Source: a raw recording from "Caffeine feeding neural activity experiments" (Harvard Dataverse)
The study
Five starved, tethered female Drosophila were imaged in 4-min trials before, during and after drinking sucrose alone (one fly), or sucrose with 8 mg/ml (one) or 40 mg/ml caffeine (three). Controls are pre-feeding trials and the sucrose-only fly; trials of one fly are repeated measures.

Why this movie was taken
It is one post-feeding trial of high-caffeine fly 3 (starved 21-23 h), on an air-supported ball, starting 28.9 min after the start of the trial in which it was fed 40 mg/ml caffeine + 8 mg/ml sucrose. Top left: two-photon cross-section of the cervical connective (ascending and descending axons as ellipses; paired giant fibres at the dorsal midline), dorsal up (inferred), 0.48 µm/px across; green pan-neuronal GCaMP6f (calcium), magenta tdTomato (anatomy), not motion-corrected. Top right: motion-corrected GCaMP dF/F, black 0 or less, blue 40%, red 100%, orange 200%, yellow 300%, white 400% or more; F0 is from this trial's own dim frames, and residual motion can mimic signal, mainly at edges. Bottom: synchronised side camera, head right, scale unknown. 243 frames, 0.986 s each, 0-239.5 s, each averaging 16 scans; camera frames are averaged too, so steps are not resolved.

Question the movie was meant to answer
What activity, if any, occurs in connective axons at this time after feeding, where and when, and how does it relate to the fly's visible behaviour?

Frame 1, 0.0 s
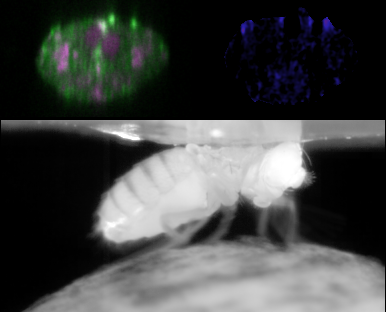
The cervical connective is the fly's neck cable: descending axons carry commands from the brain to the leg, wing and abdominal circuits of the ventral nerve cord, and ascending axons return information about the body's movement and state. This cross-section cuts those axons, so GCaMP6f reports calcium entering them when they spike, while tdTomato marks their anatomy. The two large round dorsal profiles near the midline are the giant fibres, known from other work as escape-command axons. Caffeine has several proposed targets in fly neurons, including phosphodiesterases and the ryanodine receptors that release stored calcium (PMC4751479), so a high dose might change connective firing, calcium handling or both. This trial asks whether it does, and whether behaviour changes with it.

At the start the connective is quiet. Most axons lie near baseline, with weak dF/F scattered ventrally near the midline. Somewhat stronger patches along the dorsal margin could be residual motion, and the giant fibres show no rise. The fly is turning the ball: its surface and several legs blur, faint streaks run ahead of the forelegs, and the abdomen is stretched backward with its tip clear of the ball. The abdomen is full, with pale flank exposed below the dorsal plates, probably partly from the meal, though eggs could contribute.

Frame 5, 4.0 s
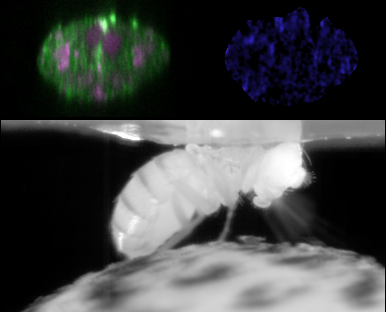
The fly changes from moving the ball to holding it nearly still while its abdomen curls under and its forelegs keep beating. Most of the bend happens within the first second and then deepens slowly, bringing the abdominal tip down to the ball. Ventral abdominal muscles, driven by motor neurons in the ventral nerve cord, probably pull it down. The forelegs blur into a fan ahead of the head while a middle leg and hind leg stay planted, which suggests foreleg rubbing or another grooming-like movement.

In the connective, the bright profile wedged just dorsal to the two giant fibres rises to about 30% dF/F at 1–2 s and falls by half at 3 s, although the forelegs continue. Its raw GCaMP brightens by roughly 20% over its usual level, against less than 10% for tdTomato, and the next dorsal profile has not brightened at 2 s. That favours brief axonal calcium linked to the stop and curl, although some tissue shift accompanies the bend. Elsewhere dF/F stays weak and scattered, with no distinct giant-fibre rise, so this behaviour needs no large, connective-wide calcium increase.

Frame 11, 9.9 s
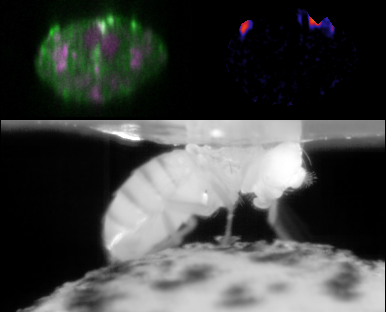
The fly adjusts its stance and partly uncurls its abdomen while its forelegs beat in bouts. It moves the ball briefly from about 5 to 7 s, blurring the surface pattern. By 7 s the middle leg is more upright, the hind leg is drawn up, and the abdomen reaches farther back with wider-spaced plates, its tip still at the ball. Ventral abdominal muscles probably relaxed somewhat, or dorsal ones contracted. The forelegs sweep a broad fan at 5.9 and 6.9 s and a narrow one at 9.9 s, so the beating varies from second to second.

Through this restepping the connective stays weak, further evidence that these movements need no broad calcium increase. At 9.9 s two groups of strong patches appear on the dorsal margin, one lateral and one on the opposite side of the midline, the lateral one faintly foreshadowed at 8.9 s. The connective shifts and blurs slightly in the same frame while its interior dF/F falls, so displacement contributes. However, raw GCaMP at both sites nearly doubles while tdTomato there rises only about 10%, which favours brief calcium in dorsal-margin axons; axons moving into the imaging plane remain a rival. The giant fibres show no rise.

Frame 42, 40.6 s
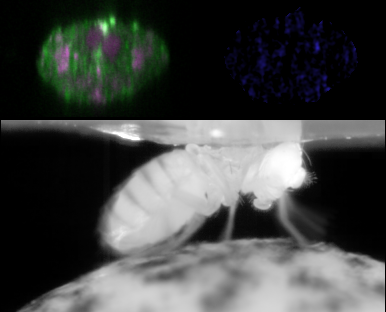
The fly keeps beating its forelegs in bouts for this half minute while it repeatedly resets its posture; the foreleg fan is wide at 23.8, 35.6 and 40.6 s and narrow in between. The abdomen stretches backward at 10.9 s and again by 25.7–27.7 s, curls down by 29.7–30.7 s, and is stretched once more at 37.6–39.6 s. At 40.6 s its trailing outline shows it starting to draw forward. Ventral and dorsal abdominal muscles probably alternate in dominance. The legs move the ball at about 17–20 s and at 39.6–40.6 s and make only smaller shifts in between. This looks like grooming-like leg movement broken by restepping, not sustained walking.

The strong dorsal-margin patches persist at 10.9 s and are gone by 11.9 s, then return at the same sites at 21.8 s. This second time the raw profiles stay sharp and the interior does not dim, and raw GCaMP rises by more than half against about 10% for tdTomato, so brief calcium in dorsal-margin axons is more likely than displacement. The site just dorsal to the giant fibres rises weakly at 17.8–18.8 and 39.6 s. dF/F nearly vanishes at 26.7–27.7 s as the raw profiles blur with the stretched abdomen, probably partly a focus change. The giant fibres show no distinct rise.

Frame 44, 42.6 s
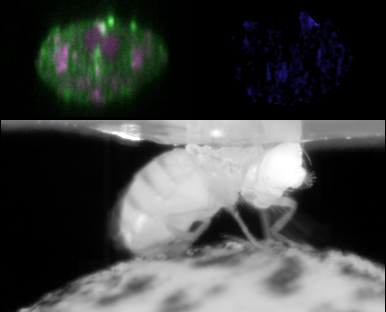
The fly ends its brief repositioning within two seconds, drawing its abdomen forward and curling it under as the ball comes nearly to rest. Legs and ball are still blurred at 41.6 s, when the abdomen has already shortened. By 42.6 s the surface pattern is sharp, a middle leg reaches forward and a foreleg is flexed beneath the head, while a fainter fan shows that foreleg movement continues. Ventral abdominal muscles probably drive the curl; its faint trailing outline suggests that the abdomen was still moving during this averaged interval.

A weak patch appears near the dorsal midline at 41.6 s and broadens along the margin at 42.6 s. It lies beside, not on, the profile wedged just dorsal to the giant fibres, which is active at 1–2 s but falls to baseline here and looks dimmer in raw GCaMP. This stop and curl therefore does not reproduce the earlier response, so that axon's calcium is not a fixed accompaniment of curling. The connective also shifts and blurs slightly, so displacement is the likelier source of the marginal patch. The giant fibres show no distinct rise.

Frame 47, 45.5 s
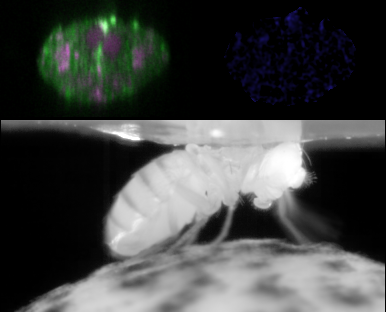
The fly breaks its stop after about a second, stepping back onto straighter legs and gradually uncurling its abdomen. At 43.5 s the middle leg swings upright and the ball surface blurs. The abdomen then lengthens backward over the next two seconds, probably as ventral muscles relax or dorsal ones take over, while its tip stays near the ball. The forelegs resume a broad fan by 44.5 s, so the foreleg rhythm continues alongside the posture change.

In the connective, the profile just dorsal to the giant fibres jumps from baseline during the pause to about 25% dF/F at 43.5 s, then fades by 45.5 s. It brightens by about 20% in raw GCaMP while tdTomato changes by about 4% and the neighbouring profile hardly changes, a strong case for axonal calcium. Its timing matches the return to stepping and the start of uncurling, not the curl or the pause, so the signal could reflect a step command or feedback from the moving legs. The faint connective-wide rise that begins at 43.5 s is small and short, and the giant fibres show no distinct rise.

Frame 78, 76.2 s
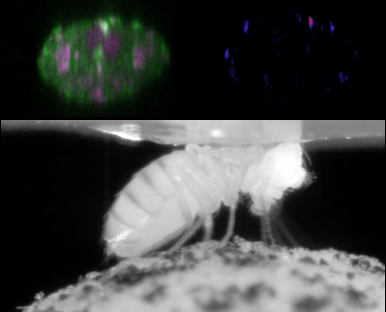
The fly alternates stepping with short pauses and ends braced and nearly still. At 55.4 s the forelegs, middle legs and ball all blur, with faint streaks behind the abdomen that may be hind-leg strokes. At 64.3 s it stops, both forelegs planted and a hind leg folded against the flank, probably in hind-leg grooming. It steps again from 65.3 s, then from about 70 s beats its forelegs over a ball that barely moves, most likely rubbing. At 75.2–76.2 s the rounded lobe beneath the head, most likely the mouthparts, protrudes, probably a partial proboscis extension.

In the connective, the site just dorsal to the giant fibres rises weakly at 53–56 s, strongly at 66.3–67.3 s and again at 73.2 s. At 66.3 s its raw GCaMP is up about 20% while tdTomato is unchanged and the next dorsal profile dims, which a shared shift cannot easily explain; this favours axonal calcium. At 75.2 s the dorsal-margin patches return as the mouthparts protrude: raw GCaMP roughly doubles against 13% for tdTomato. Dorsal-margin axons may signal mouthpart movement, though tissue moved by it remains a rival, since profiles blur and the interior dims by 76.2 s. The giant fibres show no distinct rise.

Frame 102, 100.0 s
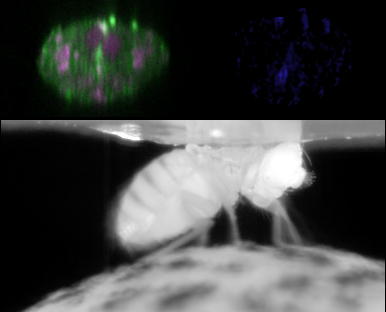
The fly's braced stance gives way to alternating stepping and grooming-like pauses. At 77.2 s it stands with its forelegs planted and mouthparts drawn back. By 80.2 s the ball surface and a middle leg blur. At 88.1 and 92.0 s the ball is nearly still and the middle legs and hind legs hold steady, while the forelegs still sweep a fan in front, more like rubbing than walking. Vigorous stepping returns by 96.0 s, when legs and ball blur together. By 99–100 s the abdomen has shortened and curled forward with a trailing blur, its tip apparently off the ball, probably through ventral abdominal muscle contraction.

The dorsal-margin patches are gone by 77.2 s, but in that same frame the site just dorsal to the giant fibres rises to about 27% dF/F, with raw GCaMP up nearly 20% and tdTomato about 3%. This clear axonal calcium comes in a brace with little leg movement, so stepping is not required. Weaker rises at 82.1 s, as the abdomen curls, and at 87.1 and 92.0 s lead to a stronger one at 96.0–97.0 s during stepping, though the raw profiles blur badly at 97.0 s. The site is silent by 100.0 s, when a faint ventral-midline streak accompanies the curl; one frame cannot separate activity from a shift. The giant fibres show no distinct rise.

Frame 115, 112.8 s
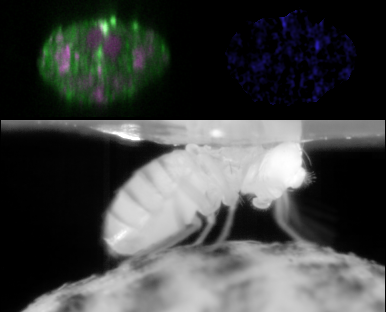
The fly turns its forward curl into a planted pause, then uncurls and restarts stepping. By 101.9 s the abdominal tip is down on the ball and the ball is nearly still, while the forelegs keep sweeping in front, most likely rubbing. The abdomen stays curled until about 106 s, then lengthens backward over two to three seconds, probably as ventral muscles relax or dorsal ones take over, with a small re-curl at 109.9 s. Leg circuits reengage at about 108–109 s, when the ball blurs. By 112.8 s the forelegs are still beating and the ball is still moving, so stepping continues as the supporting legs reset.

The ventral-midline streak at 100.0 s is gone by 101.9 s, so it marked no sustained response. The site dorsal to the giant fibres rises weakly at 101.9 s, is nearly quiet through the held curl, then rises at 108.9 s and stays raised through 112.8 s. This sustained rise begins with stepping, as does a faint connective-wide increase from 109.9 s, so walking-related axonal activity is plausible, though movement-linked focus changes could contribute. A small spot lateral to one giant fibre is too brief to interpret; the giant fibres show no distinct rise.

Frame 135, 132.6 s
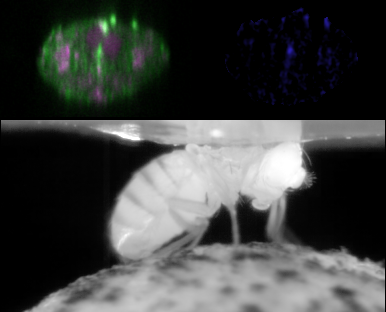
The fly stops stepping and moves into leg movements that look more like grooming. Its leg circuits drive the ball until 116.8 s, stop briefly at 117.8 s, when the abdomen stretches backward off the ball and a hind leg is folded against the flank, and drive it again at 119.8–120.7 s. From 122.7 s it makes only smaller moves, the largest at 126.7 s. By 132.6 s the forelegs are drawn together beneath the head with only slight blur, and a hind leg is again folded against the flank, suggesting abdominal grooming or hind-leg rubbing, though no stroke is resolved.

The connective's faint, widespread dF/F and the rise just dorsal to the giant fibres both persist through 116.8 s, drop together at 117.8 s and return at 119.8–120.7 s with stepping. That repeats the walking link, but raw GCaMP dims and the profiles blur at 117.8 s, so a focus change probably deepens the drop. The site rises again at 126.7 s with the brief ball movement and is silent from 129.6 s. Spots on bright dorsal profiles and a midline patch just ventral to the giant fibres are visible from 129.6 s, possibly axonal calcium accompanying the new leg pattern, or a small tissue shift. The giant fibres show no distinct rise.

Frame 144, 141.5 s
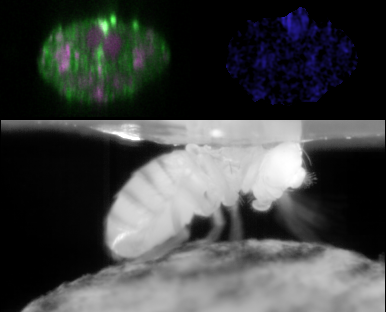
The fly leaves the grooming-like pause and returns to bouts of stepping. The hind leg is lowered by 136.6 s, and the forelegs separate and sweep forward again. Leg circuits nudge the ball at 133.6 s, move it clearly at 136.6–138.6 s, pause at 139.5–140.5 s and drive it again at 141.5 s, when foreleg strokes merge into a broad fan. The abdomen lengthens backward, probably as ventral muscles relax or dorsal ones take over.

In the connective, the site just dorsal to the giant fibres jumps from near baseline at 133.6 s to about 26% dF/F at 134.6 s, after the small nudge but before sustained stepping, so its calcium could prepare the bout or follow the first movement. It peaks at just over 30% at 136.6–137.6 s, nearly vanishes at 140.5 s and returns at 141.5 s, with raw GCaMP brighter by up to about 20% and tdTomato by no more than 3%. The weak widespread rise follows the same move–pause–move sequence, strengthening the case for walking-related axonal activity, although movement-linked focus changes remain possible. The midline patch ventral to the giant fibres has faded, and they show no distinct rise.

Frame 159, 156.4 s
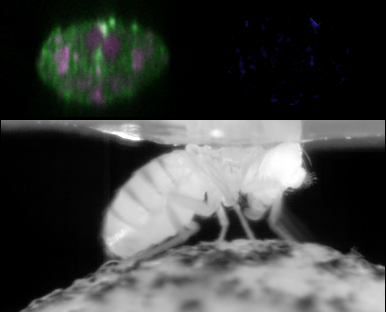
The fly trades stepping for a planted stance with bouts of foreleg beating. Its leg circuits have stopped driving the ball by 143.5 s, make small repositions at 146.5 and 148.5 s that reset the middle and hind legs, then hold them planted. At 151.4 and 154.4 s the forelegs sweep a broad fan over a still ball, most likely rubbing. The lobe beneath the head, most likely the mouthparts, protrudes at 149.4 s and again at 156.4 s, when one foreleg is braced with only a faint fan.

In the connective, the widespread dF/F falls with stepping. The site just dorsal to the giant fibres is silent by 144.5 s, jumps to about 22% dF/F at 147.5 s with the ball still between the two repositions, and rises again at 151.4 and 154.4 s during rubbing, with a weak widespread rise. This weakens my walking-related reading: the axons may be active during vigorous leg movement generally, including foreleg beating. At 156.4 s nearly all dF/F vanishes as raw GCaMP dims and the tissue shifts slightly, so a focus change tied to the mouthpart movement could explain part of the drop. The giant fibres show no distinct rise.

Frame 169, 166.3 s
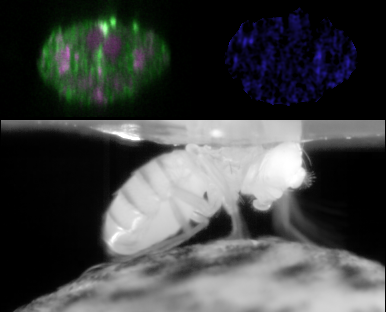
The fly continues grooming-like foreleg beating with partial proboscis extensions, then goes back to stepping. The lobe beneath the head, most likely the mouthparts, stays protruded at 157.4–158.3 s and protrudes again at 162.3 s. At 159.3 s the forelegs sweep a broad fan over a nearly still ball while the middle legs stay planted. The hind leg is drawn up by 164.3 s, and by 166.3 s the middle legs and ball blur together as leg circuits drive the ball.

In the connective, the dorsal-margin patches appear at 157.4 s and again at 162.3 s, both while the mouthparts protrude, with raw GCaMP up by about a third to two thirds on the lateral side and tdTomato by 5–13%. That strengthens a mouthpart link, as axonal calcium or as tissue moved with the proboscis. Ascending neurons active during proboscis extension are known from other work (PMC10076225). The site just dorsal to the giant fibres rises at 159.3 s, is silent at 161.3–162.3 s despite some foreleg blur, and is compact again at 164.3 s, before the clear stepping. It then weakens as a broader dF/F rise, including lateral axon groups, accompanies stepping, so its link to leg movement is loose. The giant fibres show no distinct rise.

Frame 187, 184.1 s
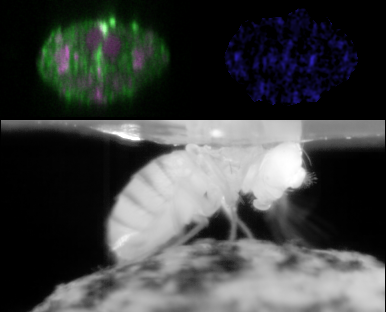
The fly keeps alternating short stepping bouts with planted pauses, ending in a pause with its abdomen curled. Leg circuits have stopped driving the ball by 169.2 s, while the forelegs still sweep in front. Middle legs blur at 175.2 s, the forelegs beat their broadest fan at 176.2 s, and the ball moves at 177.2 s before a near-still stance at 178.1 s. At 180.1 s both forelegs are planted while the lobe beneath the head, most likely the mouthparts, protrudes and shows two outlines, probably a proboscis extension. Stepping returns at 181.1–183.1 s, and by 184.1 s the middle legs are planted apart.

The connective is nearly silent at 169.2 s. The site just dorsal to the giant fibres rises to about 23% dF/F at 173.2 s over a still ball. A broad rise starts with the foreleg beating at 176.2 s and peaks at 178.1 s, just after the ball moves, so it trails movement. At 180.1 s the strongest dorsal-margin patches of the trial appear with the proboscis movement: lateral raw GCaMP rises more than 2.5-fold against 25% for tdTomato, the profiles stay sharp and tdTomato anatomy barely changes. Brief calcium in dorsal-margin axons is therefore likelier than displacement. As the patches fade, the midline site reaches about 33% at 182.1 s. The giant fibres show no distinct rise.

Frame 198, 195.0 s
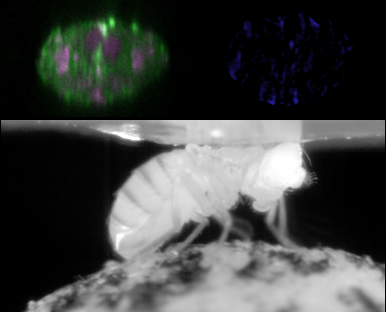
The fly settles from foreleg beating into a braced stance. At 185.1–186.1 s its abdomen lengthens backward and the tip lifts clear of the ball while both forelegs rest on the surface. By 187.0 s the tip is down again, probably because ventral abdominal muscles contracted, and a faint foreleg fan returns. The fly has reset its legs by 190.0 s and holds them planted, with little foreleg blur, until a middle leg lifts at 194.0 s and swings at 195.0 s.

The connective is nearly silent at 186.1 s, rises broadly to a peak at 188.0 s, including about 27% dF/F just dorsal to the giant fibres, and falls again by 190.0 s. That peak comes about a second after the re-curl, with forelegs still moving, so feedback from the posture change is as plausible as a command; one such pairing cannot exclude a focus change. A small lateral spot is visible from 186.1 to 191.0 s and strongest at 188.0 s; its persistence makes local axonal calcium plausible, though it lies near the edge. At 195.0 s dF/F almost disappears as raw GCaMP dims, even though a leg is moving. The giant fibres show no distinct rise.

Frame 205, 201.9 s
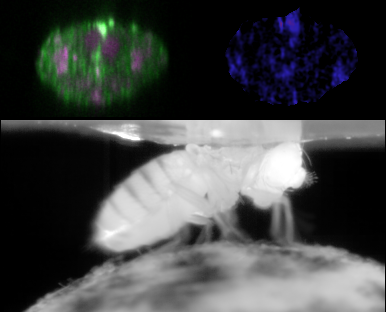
The fly breaks its braced stance with foreleg beating, then starts stepping as its abdomen straightens. Forelegs blur at 196.0 s and sweep a broad fan at 197.9 s, with small shifts of the ball and the supporting legs largely planted. A middle leg lifts again at 199.9 s. The abdomen uncurls steadily, its tip lifting off the ball by 200.9 s as several legs and the ball blur. Ventral abdominal muscles probably relax while dorsal ones contract, alongside renewed leg-circuit drive.

In the connective, dF/F just dorsal to the giant fibres is raised at 196.0 and 197.9 s with stronger foreleg blur, but is higher still, about 21%, at 198.9 s, when the fan has shrunk. The match to foreleg beating is therefore only approximate. Dorsal-margin patches at 200.9 s last one frame; raw GCaMP there rises by about a third and tdTomato by 5%, so brief calcium is possible but motion is not excluded. At 201.9 s the midline site reaches about 27% and its raw GCaMP brightens by about 20% while tdTomato hardly changes, favouring axonal calcium during stepping; a ventrolateral patch near the edge is less certain. The giant fibres show no distinct rise.

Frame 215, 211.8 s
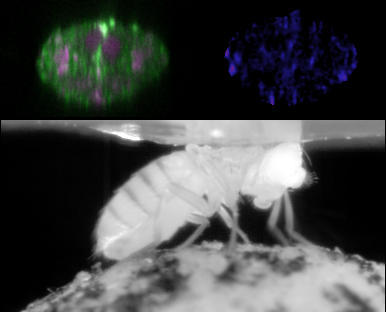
The fly stops stepping, re-curls its abdomen, and then alternates brief leg movements with planted stances. By 203.9 s the abdomen has shortened with its tip back near the ball, probably through ventral abdominal muscle contraction, and the ball has nearly stopped. The legs reposition at 204.9 s and are braced by 206.8 s. At 208.8 s the forelegs sweep a broad fan over a nearly still ball, most likely rubbing. The ball moves again at 209.8 s, and by 211.8 s all visible legs are planted and the abdomen is partly lengthened.

In the connective, the site just dorsal to the giant fibres stays near 25% dF/F at 202.9 s, falls silent as the fly stops at 203.9 s, returns at 204.9–205.9 s with the leg reset, is silent in the brace at 206.8 s, and stays raised from 207.8 s through rubbing, ball movement and the final planted stance. The match to movement is good but not complete. Brief dorsal-margin patches at 206.8 s carry a modest raw GCaMP increase, so calcium and motion both remain possible. Lateral and ventral spots have strengthened together over several seconds as the tissue drifts slowly, so this may be gradual calcium or displaced profiles. The giant fibres show no distinct rise.

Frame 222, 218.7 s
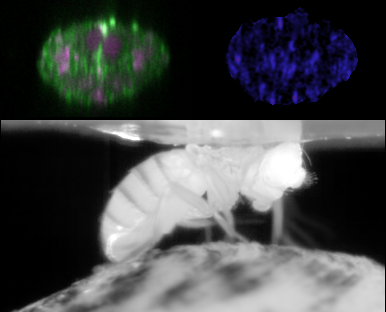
The fly beats its forelegs, braces, then curls its abdomen as it restarts stepping. The foreleg fan at 212.8–213.8 s, among the broadest of the trial, comes with slight ball movement, so it may combine rubbing and small steps; the mouthparts appear to protrude at 213.8 s. By 215.7 s the ball is nearly still and the supporting legs are planted. The abdomen begins curling forward at 217.7 s, probably through ventral abdominal muscles, and by 218.7 s it is shorter while leg circuits reset the middle and hind legs and drive the ball.

In the connective, the site just dorsal to the giant fibres is raised with the broad fan at 212.8 s, nearly silent at 213.8 s despite continued beating, and strongest, about 31% dF/F, at 215.7 s during the brace, with raw GCaMP up about 20% and tdTomato 2%. The rise precedes stepping, but the site is still active at 217.7 s and has weakened by 218.7 s. Movement-linked and movement-free rises therefore alternate at one site. Weak interior dF/F has climbed to about 12%, its highest so far, with tdTomato steady. Gradual axonal calcium is possible, but slow tissue drift is a rival. No dorsal-margin patch accompanies the mouthpart protrusion, so that link is not fixed. The giant fibres show no distinct rise.

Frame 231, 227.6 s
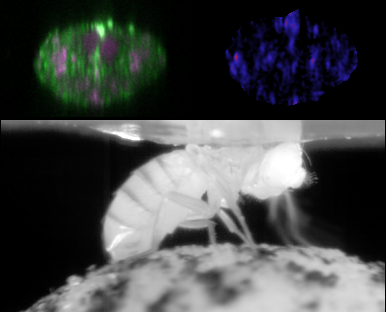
The fly winds down its stepping into a planted stance while holding its abdomen curled. Legs and ball still blur slightly at 219.7 s, but from 220.7 s the ball makes only small shifts as the middle and hind legs reposition, and one middle leg is briefly raised at 222.7 and 225.6 s. Ventral abdominal muscles probably keep contracting, because the tip stays near the ball throughout. The lobe beneath the head, most likely the mouthparts, draws up by 220.7 s and stays there. The forelegs sweep a broad fan at 224.7 s, blur less at 225.6 s and beat again at 227.6 s, most likely rubbing.

At 219.7 s the whole connective jumps by nearly 2 µm and stays displaced, probably with a change in head, neck or mouthpart posture. The dorsal spot in that blurred frame is therefore probably displacement, as is a lateral spot that switches on then and persists. The site just dorsal to the giant fibres is nonetheless strong at 220.7 s, when the profiles are sharp again and the ball is almost still. It falls by 222.7 s, stays low through the beating at 224.7 s, and rises again at 227.6 s, with raw GCaMP about 20% brighter and tdTomato hardly changed, favouring axonal calcium. The giant fibres show no distinct rise.

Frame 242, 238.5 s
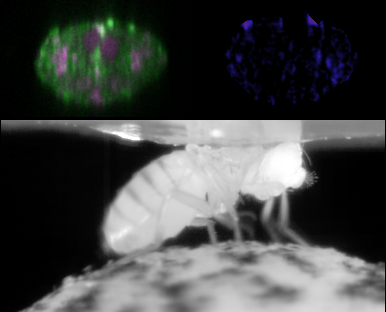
The fly makes one short step, then stands for several seconds with a middle leg held off the ball. At 229.6 s its leg circuits move the ball and that leg lifts; from 230.6 to 237.5 s it stays flexed, its tip hooked in the air, while the other supporting legs remain planted and the forelegs keep beating at times. Sustained flexor drive probably holds it, perhaps as an interrupted step or grooming posture. It moves again at 238.5 s, when its image splits into blurred positions and the foreleg fan narrows. Caffeine could contribute, but this trial alone cannot show that.

In the connective, the site just dorsal to the giant fibres is active through the step (about 26% dF/F at 229.6 s), falls by 231.6 s, returns weakly at 233.6 and 235.5 s, and is silent by 238.5 s, with dimmer raw GCaMP. Interior dF/F drifts down from about 13% but with peaks at 233.6 and 235.5 s, so the sustained leg lift has no steady calcium counterpart here. Dorsal-margin patches flash at 235.5 s with sharp profiles and a lateral raw GCaMP rise far larger than that of tdTomato, which favours brief axonal calcium; weaker ones at 238.5 s come with blur and dimming, so displacement is as likely. The giant fibres show no distinct rise.

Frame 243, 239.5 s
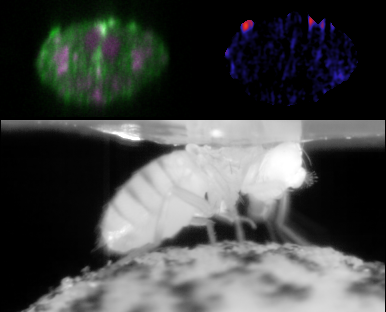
The fly holds its middle leg up and moves its mouthparts, ending the trial braced rather than walking. The raised leg was split into two blurred positions at 238.5 s and is sharp again in the same hooked posture, so flexor drive probably resumed after a brief twitch. A blurred lobe now hangs beneath the head, most likely the mouthparts caught moving in a partial proboscis extension, though a drawn-up foreleg is possible; a faint foreleg fan remains ahead. The ball and supporting legs barely move. The abdomen uncurls slightly.

In the connective, the dorsal-margin patches strengthen at the same sites as the lobe drops, repeating a pairing seen at 75.2, 157.4, 162.3 and 180.1 s. The raw profiles blur and shift, so displacement contributes, but lateral raw GCaMP rises by over 80% against about 9% for tdTomato, so calcium in dorsal-margin axons tied to mouthpart movement is plausible. The site just dorsal to the giant fibres stays near baseline, and they show no distinct rise. Across this trial, the best-supported activity is intermittent calcium at that site, loosely linked to leg movement, and brief dorsal-margin events often paired with mouthpart movement; this trial alone cannot assign either to caffeine.

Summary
Axons in the cervical connective carry commands from the brain to the ventral nerve cord and return information about movement and body state; calcium enters them when they spike. About half an hour after caffeine feeding, the fly alternates short stepping bouts (such as 55.4, 96.0, 141.5 and 201.9 s) with planted pauses in which the forelegs often beat, probably rubbing. Its abdomen repeatedly curls forward and lengthens again, probably as ventral and dorsal muscles trade dominance. A lobe beneath the head, most likely the mouthparts, protrudes briefly (such as 75.2, 157.4, 162.3, 180.1 and 239.5 s). From 230.6 s the fly holds a middle leg off the ball, with a brief movement at 238.5 s.

The connective stays mostly near baseline. A profile just dorsal to the giant fibres rises intermittently to about 20–33% dF/F (2.0, 43.5, 66.3, 77.2, 134.6–141.5, 182.1, 201.9, 215.7, 220.7, 227.6 s). Dorsal-margin patches flash for one or two frames on both sides of the midline (9.9, 21.8, 75.2, 180.1, 235.5, 239.5 s). Weak interior dF/F climbs from about 3% to 8% after 160 s, alongside slow tissue drift; at 219.7 s the whole connective jumps by nearly 2 µm.

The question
The movie answers this partly. Axonal calcium just dorsal to the giant fibres is the best-supported activity: raw GCaMP there rises about 20% at its clearest peaks, against 0–8% for tdTomato, without a matching change in the next profile at 66.3 and 201.9 s. It averages 11% dF/F in the third of frames with most ball blur and 7% in the sharpest third, and is similarly related to foreleg beating (correlations near 0.4), but also peaks in still stances (77.2, 215.7 s). The dorsal-margin events were probably not displacement alone: raw GCaMP roughly doubles at several of them against 5–25% for tdTomato. They often coincide with mouthpart protrusion, though not at 9.9 or 21.8 s. No strong connective-wide surge occurs, and the giant fibres never rise distinctly, but their profiles carry little GCaMP signal. The same fly before feeding and the sucrose-only fly also show intermittent signal near this dorsal-midline site in a similar share of frames, and more interior fluctuation, so nothing here marks a caffeine effect; F0 is set per trial and few flies are compared.

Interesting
1. The dorsal-midline site rises both with movement and in stillness. In other work, walking-encoding descending axons lie dorsally and some rest-encoding ones lie medially near the giant fibres (PMC9605690), so several axons could share this profile. It does not consistently lead stepping: its relation to movement is strongest within the same second. Confidence is moderate. Faster imaging aligned to ball rotation, then silencing identified axons, would test this.

2. The abdomen often curls abruptly but lengthens more gradually: large one-second forward shifts outnumber backward ones about two to one. After 101.9 s the curl was held about four seconds before uncurling. Curling could be actively driven and uncurling partly passive, perhaps influenced by a full gut or eggs; the cause is a guess. Abdominal tracking with muscle recordings, in fed, unfed and virgin flies, would help.

3. Dorsal-margin flashes often pair with mouthpart protrusion. Ascending neurons active in trains of proboscis extensions are known (PMC10076225), but whether they run here is unknown, and the proboscis might also move the tissue. The pairing is fairly clear, its cause uncertain. A closer view of the mouthparts, and a calcium-insensitive control, would decide.

